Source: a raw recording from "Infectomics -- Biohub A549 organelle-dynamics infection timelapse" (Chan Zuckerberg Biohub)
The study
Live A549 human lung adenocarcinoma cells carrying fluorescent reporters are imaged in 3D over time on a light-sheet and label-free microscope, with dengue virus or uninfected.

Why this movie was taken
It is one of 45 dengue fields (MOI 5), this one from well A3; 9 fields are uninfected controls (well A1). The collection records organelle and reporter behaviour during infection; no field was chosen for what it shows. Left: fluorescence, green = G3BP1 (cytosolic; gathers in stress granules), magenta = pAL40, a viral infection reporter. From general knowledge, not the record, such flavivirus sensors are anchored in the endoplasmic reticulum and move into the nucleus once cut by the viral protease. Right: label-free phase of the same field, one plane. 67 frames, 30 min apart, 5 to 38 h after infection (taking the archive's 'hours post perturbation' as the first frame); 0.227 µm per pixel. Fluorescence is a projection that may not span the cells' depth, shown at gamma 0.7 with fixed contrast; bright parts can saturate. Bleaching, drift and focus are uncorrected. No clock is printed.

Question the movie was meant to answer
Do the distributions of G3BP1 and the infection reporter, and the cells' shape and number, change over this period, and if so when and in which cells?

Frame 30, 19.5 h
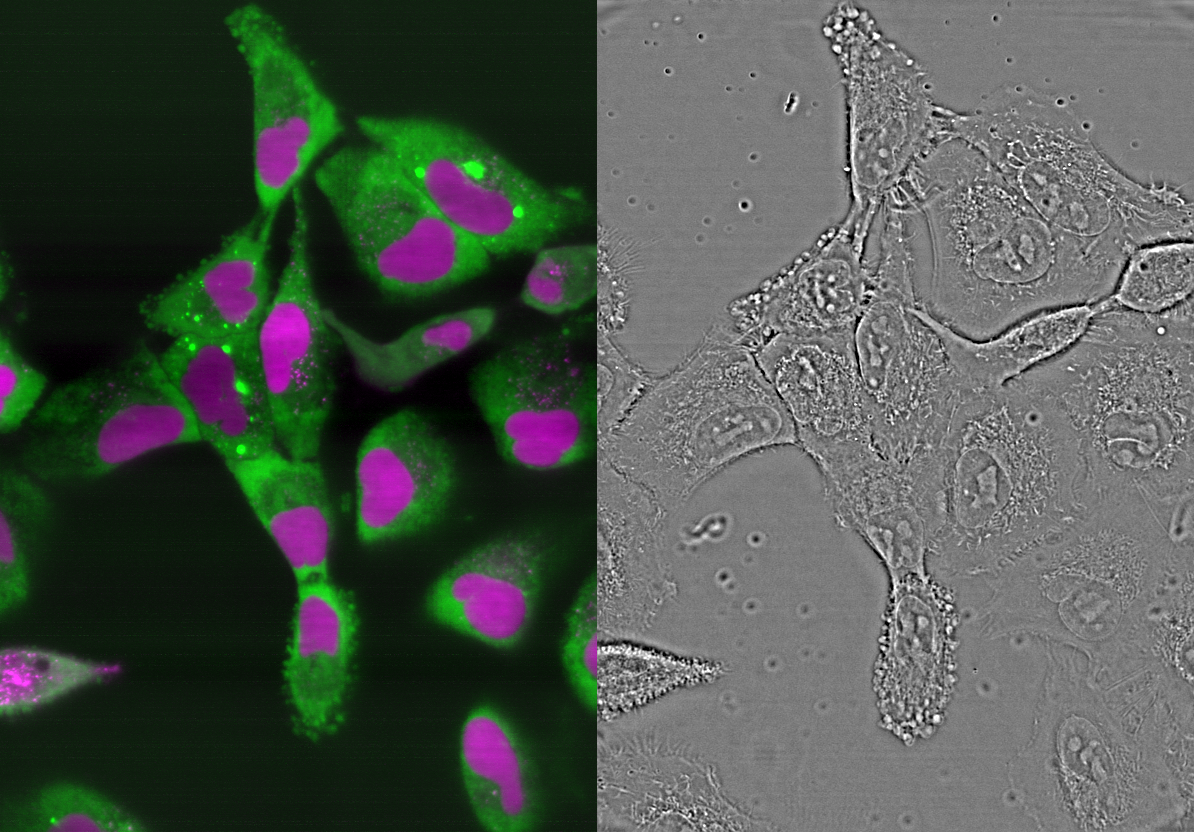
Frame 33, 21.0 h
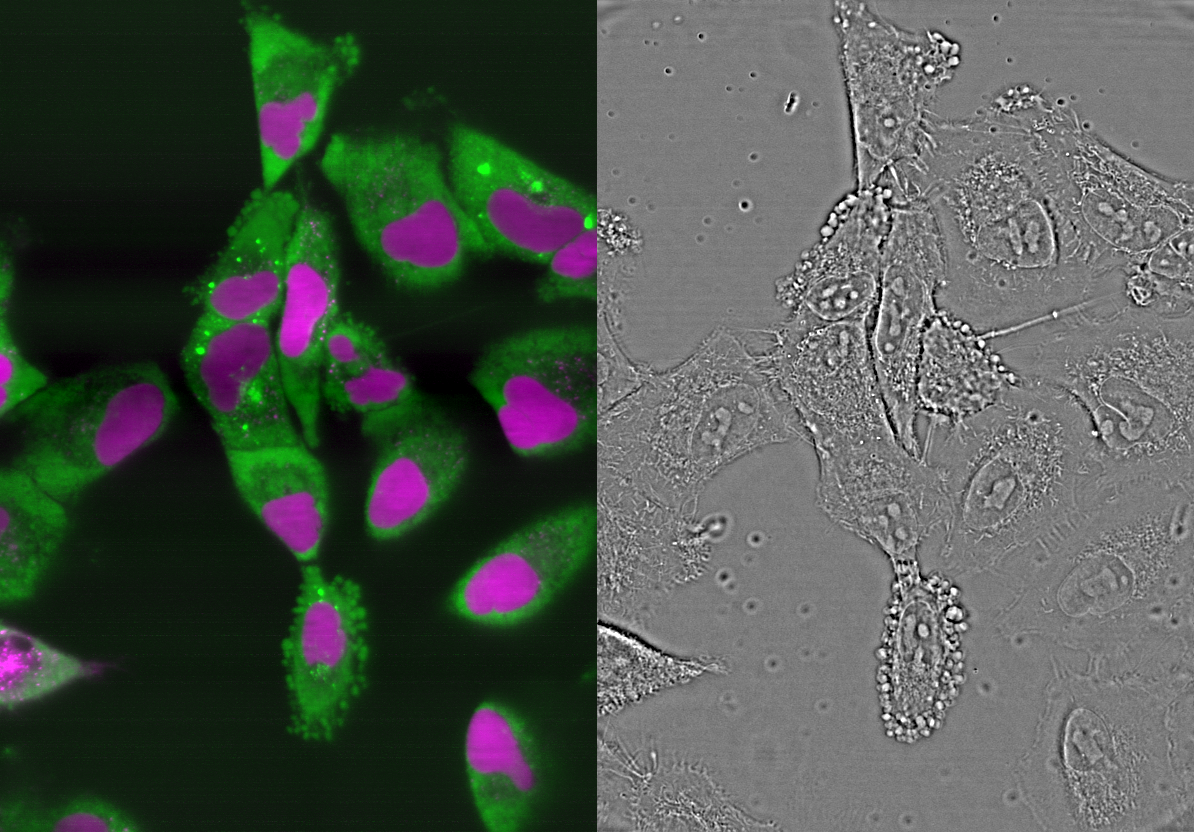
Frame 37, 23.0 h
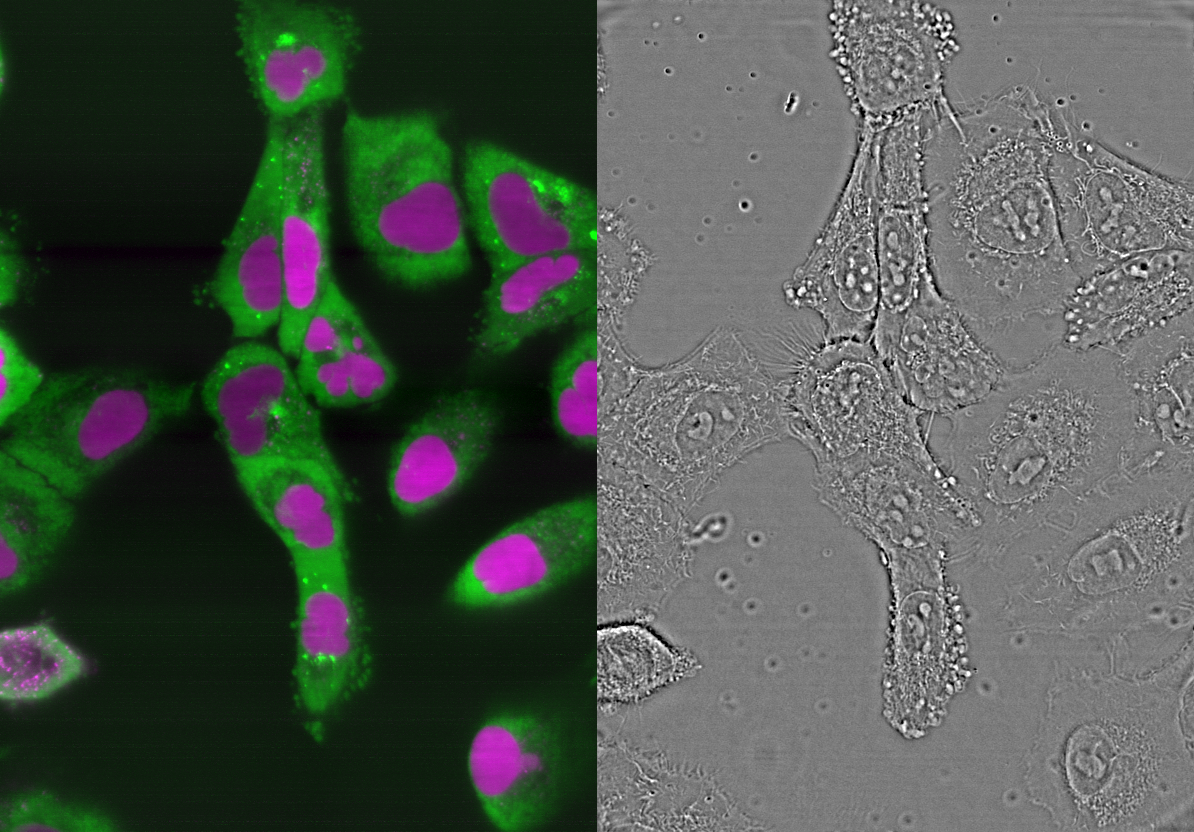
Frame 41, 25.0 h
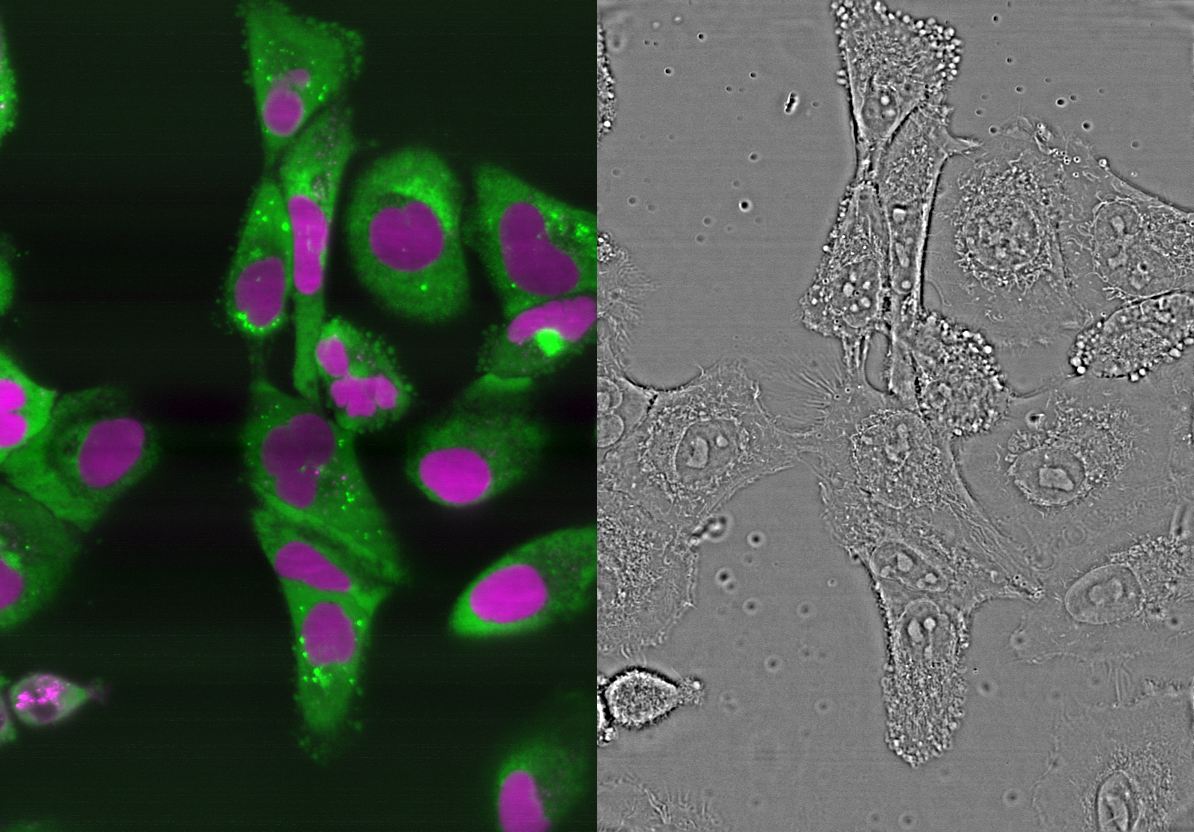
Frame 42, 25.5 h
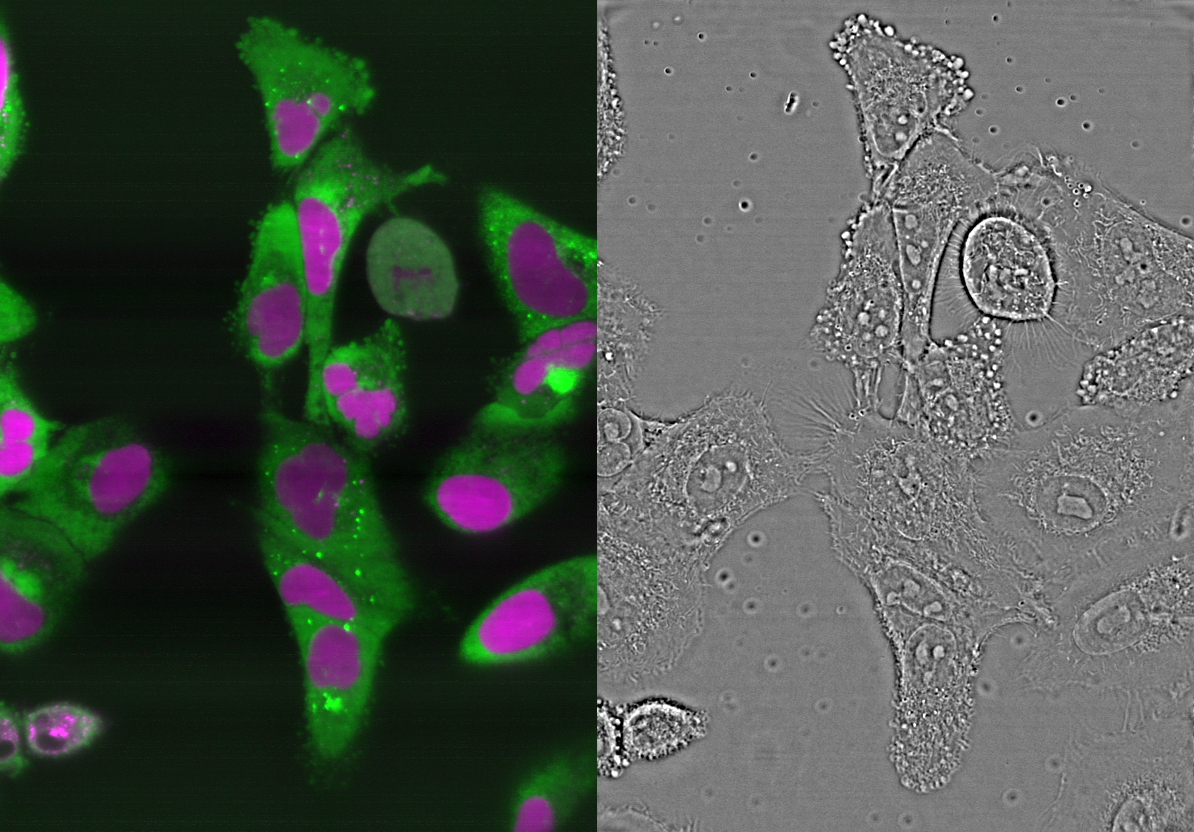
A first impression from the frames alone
One cell re-forms G3BP1 foci about every five hours. Seen: foci appear at about 19.5 h, thin out by 23 h, return at about 24-24.5 h, are nearly gone by 25.5 h, reappear at 29 h, dwindle to a patch by 31 h, and return by 34 h. The four onsets are therefore roughly evenly spaced. The outer sister's first two pulses, at 17.5 and about 22 h, are also 4-5 h apart but out of phase with these. Known: stress granules oscillate in hepatitis C virus-infected cells as eIF2alpha phosphorylation and its reversal alternate. Inference: a delayed negative feedback, such as GADD34 recovery after PKR activation, could act as a slow oscillator in each cell, and sisters need not share its phase. Four episodes scored by eye in one cell could be chance, and later overlap with the uppermost cell obscures whether a fifth began near 38 h.

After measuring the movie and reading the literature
Stress-granule-like spots come and go in dengue-infected cells
In one dengue-infected lung cell, bright clusters of the stress-granule protein G3BP1 formed five times, 3.5 to 5 hours apart, and 12 of 39 automatically followed infected cells with clusters crossed the threshold more than once, but at 2 to 16 hour gaps, so there is no evidence of a shared clock.

The tests that would decide this claim, 3D scoring of foci and curated intervals from all 45 fields, could not be run, and the pooled intervals available speak against a common five-hour period.

What is seen: in the one cell named by the first reader, G3BP1 gathers into bright foci at 19.5, 24, 29 and 34 h, as claimed, and again at 37.5 h. Each rise is 2.1-5.2 times the last low frame before it, and the episodes are plain in unprocessed frames. Intervals are 4.5, 5, 5 and 3.5 h, so the fifth arrives early. Its sister pulses at 17.5 and 22 h, out of phase.

The three claimed gaps differ in quality. In the first, a few foci persist. In the second the cell is flat, its nucleus in view and its cytosol smooth, so dissolution is well supported. In the third the rounded cell's nucleus drops out of the projection; the foci had already dwindled to a patch, but the projection could have hidden the remainder. No raw stack was available to settle it.

Recurrence occurs elsewhere. In five dengue fields, 39 of 59 long automatic tracks show foci and 12 of those 39 cross threshold again. The 13 intervals range from 2 to 16 h, median 6 h, with only 4 of 13 between 3.5 and 5.5 h. Tracking errors inflate this spread and early track ends hide repeats. Six repeating cells in four other fields were looked at: four have first-to-second intervals of about 3.5-5.5 h, one 8.5 h, and one at the image edge 7.5 or 15 h. They were chosen because they repeat. In the uninfected field 0 of 3 tracks cross the stricter threshold, though 1 of 3 crosses a looser one twice; nine sampled frames show no cytoplasmic foci like those of infected cells. This control is small.

For the named cell, memoryless gaps give equally even intervals in 7-14% of simulations; its first three intervals alone are rarer, about 2%. Neither figure corrects for choosing the most regular-looking cell. Changes are not synchronised between fields, though onsets bunch within field A2.

Untested: whether the foci are true stress granules, and any mechanism. Roth et al. 2017, the nearest paper opened, states that dengue induces few sporadically oscillating stress granules in Huh7 cells but finds no eIF2alpha phosphorylation there, so the PKR-GADD34 loop cannot be assumed. The 2012 paper it cites could not be opened and may hold more. What remains new is recurrence within individually followed dengue-infected A549 cells. Irregular switching is the more likely account; a slow oscillator is possible but unsupported beyond a few cells.

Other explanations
1. Irregular switching plus selection of the most regular-looking cell, about 65%. For: pooled intervals spread over 2-16 h; memoryless gaps with resampled pulse lengths give CV as low as the four intervals (0.16) in 7-14% of simulated cells, before correcting for selection. Against: the first three intervals alone (CV 0.06) arise in about 2%, also uncorrected; and by eye 6 of 8 first-to-second intervals, counting both sisters, are 3.5-5.5 h, though those cells were chosen because they repeat. The simulation assumed mean gaps of 1.5 and 2.75 h rather than fitting them.
2. Delayed negative feedback, about 15%. For: those 6 of 8. Against: 4 of 13 automatic intervals, no pathway readout, and the published lack of eIF2alpha phosphorylation in dengue-infected Huh7 cells.
3. Foci move out of the imaged depth, about 10% as the main cause. For: nucleus lost at frames 55-60. Against: frames 42-48, and gaps in A2 tracks 8 and 10 and B1 track 6, have nucleus and cytosol in view. No raw 3D stack was available.
4. Shared imaging or medium disturbance, under 5% across fields. Against: frame-to-frame changes in spot number are uncorrelated between fields (|r| at most 0.2). Not excluded locally: 7 of 18 onsets in A2 fall at frames 40-42.
5. Blebs, cell edges or neighbours' foci scored as pulses: under 5% for the named cell, whose interior foci are visible unprocessed; substantial for automatic tracks.

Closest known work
Nearest opened: PMC5225315 (Roth et al. 2017, mBio; opened), which states that 'infection of Huh7 cells with DENV induced few sporadically oscillating SGs', citing Ruggieri 2012. Same: dengue, granules that come and go. Differs: Huh7 rather than A549; few and sporadic; no interval in the passages read; its fixed-cell assay saw no SGs in DENV-infected Huh7, eIF2alpha phosphorylation stayed basal despite PKR phosphorylation, and PKR loss did not relieve translation suppression. Left as new: recurrence within individually followed dengue-infected A549 cells, with intervals. PMC3873964 (Ruggieri et al. 2012, 'Dynamic oscillation of translation and stress granule formation mark the cellular response to virus infection'): tried, not in the open collection; probably the true closest, so it may already contain dengue intervals. PMC13497286 (queried): no match for 'oscillat', 'dengue', 'DENV' or 'time-lapse'. PMC6399301 (circadian SG control, uninfected), PMC10830107 and PMC8857493 (flavivirus antagonism of SGs): search openings only.

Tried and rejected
Not run: 3D scoring of foci, all 45 fields, faster imaging, eIF2alpha/translation/GADD34 readouts, and hand-curated intervals for every cell; the named regularity claim needs these. Withdrawn: an earlier draft used B2 track 8 as a cell that stayed clear for 13 h; its nucleus and surroundings change abruptly between frames 40 and 41 and a focus-bearing neighbour appears beside it, so the track probably switched cells. B3 track 11 (automatic, no second crossing after 15.5 h) was never checked by eye and is not used. No verified long non-repeater therefore remains. Earlier detectors scored edges, nuclear rims and neighbours; checks returned nothing. Automatic tracks give 62 of at least 30 frames in six fields and contain neighbour errors. Nuclear segmentation depends on the reporter, so uninfected cells are poorly tracked. The whole-field spot count is non-specific: the uninfected field begins with 91, more than any infected field's 19-70, before falling to about 43 while infected fields rise to 114-225. Two B2 tracks cross threshold at frame 1, unlikely to be infection pulses.

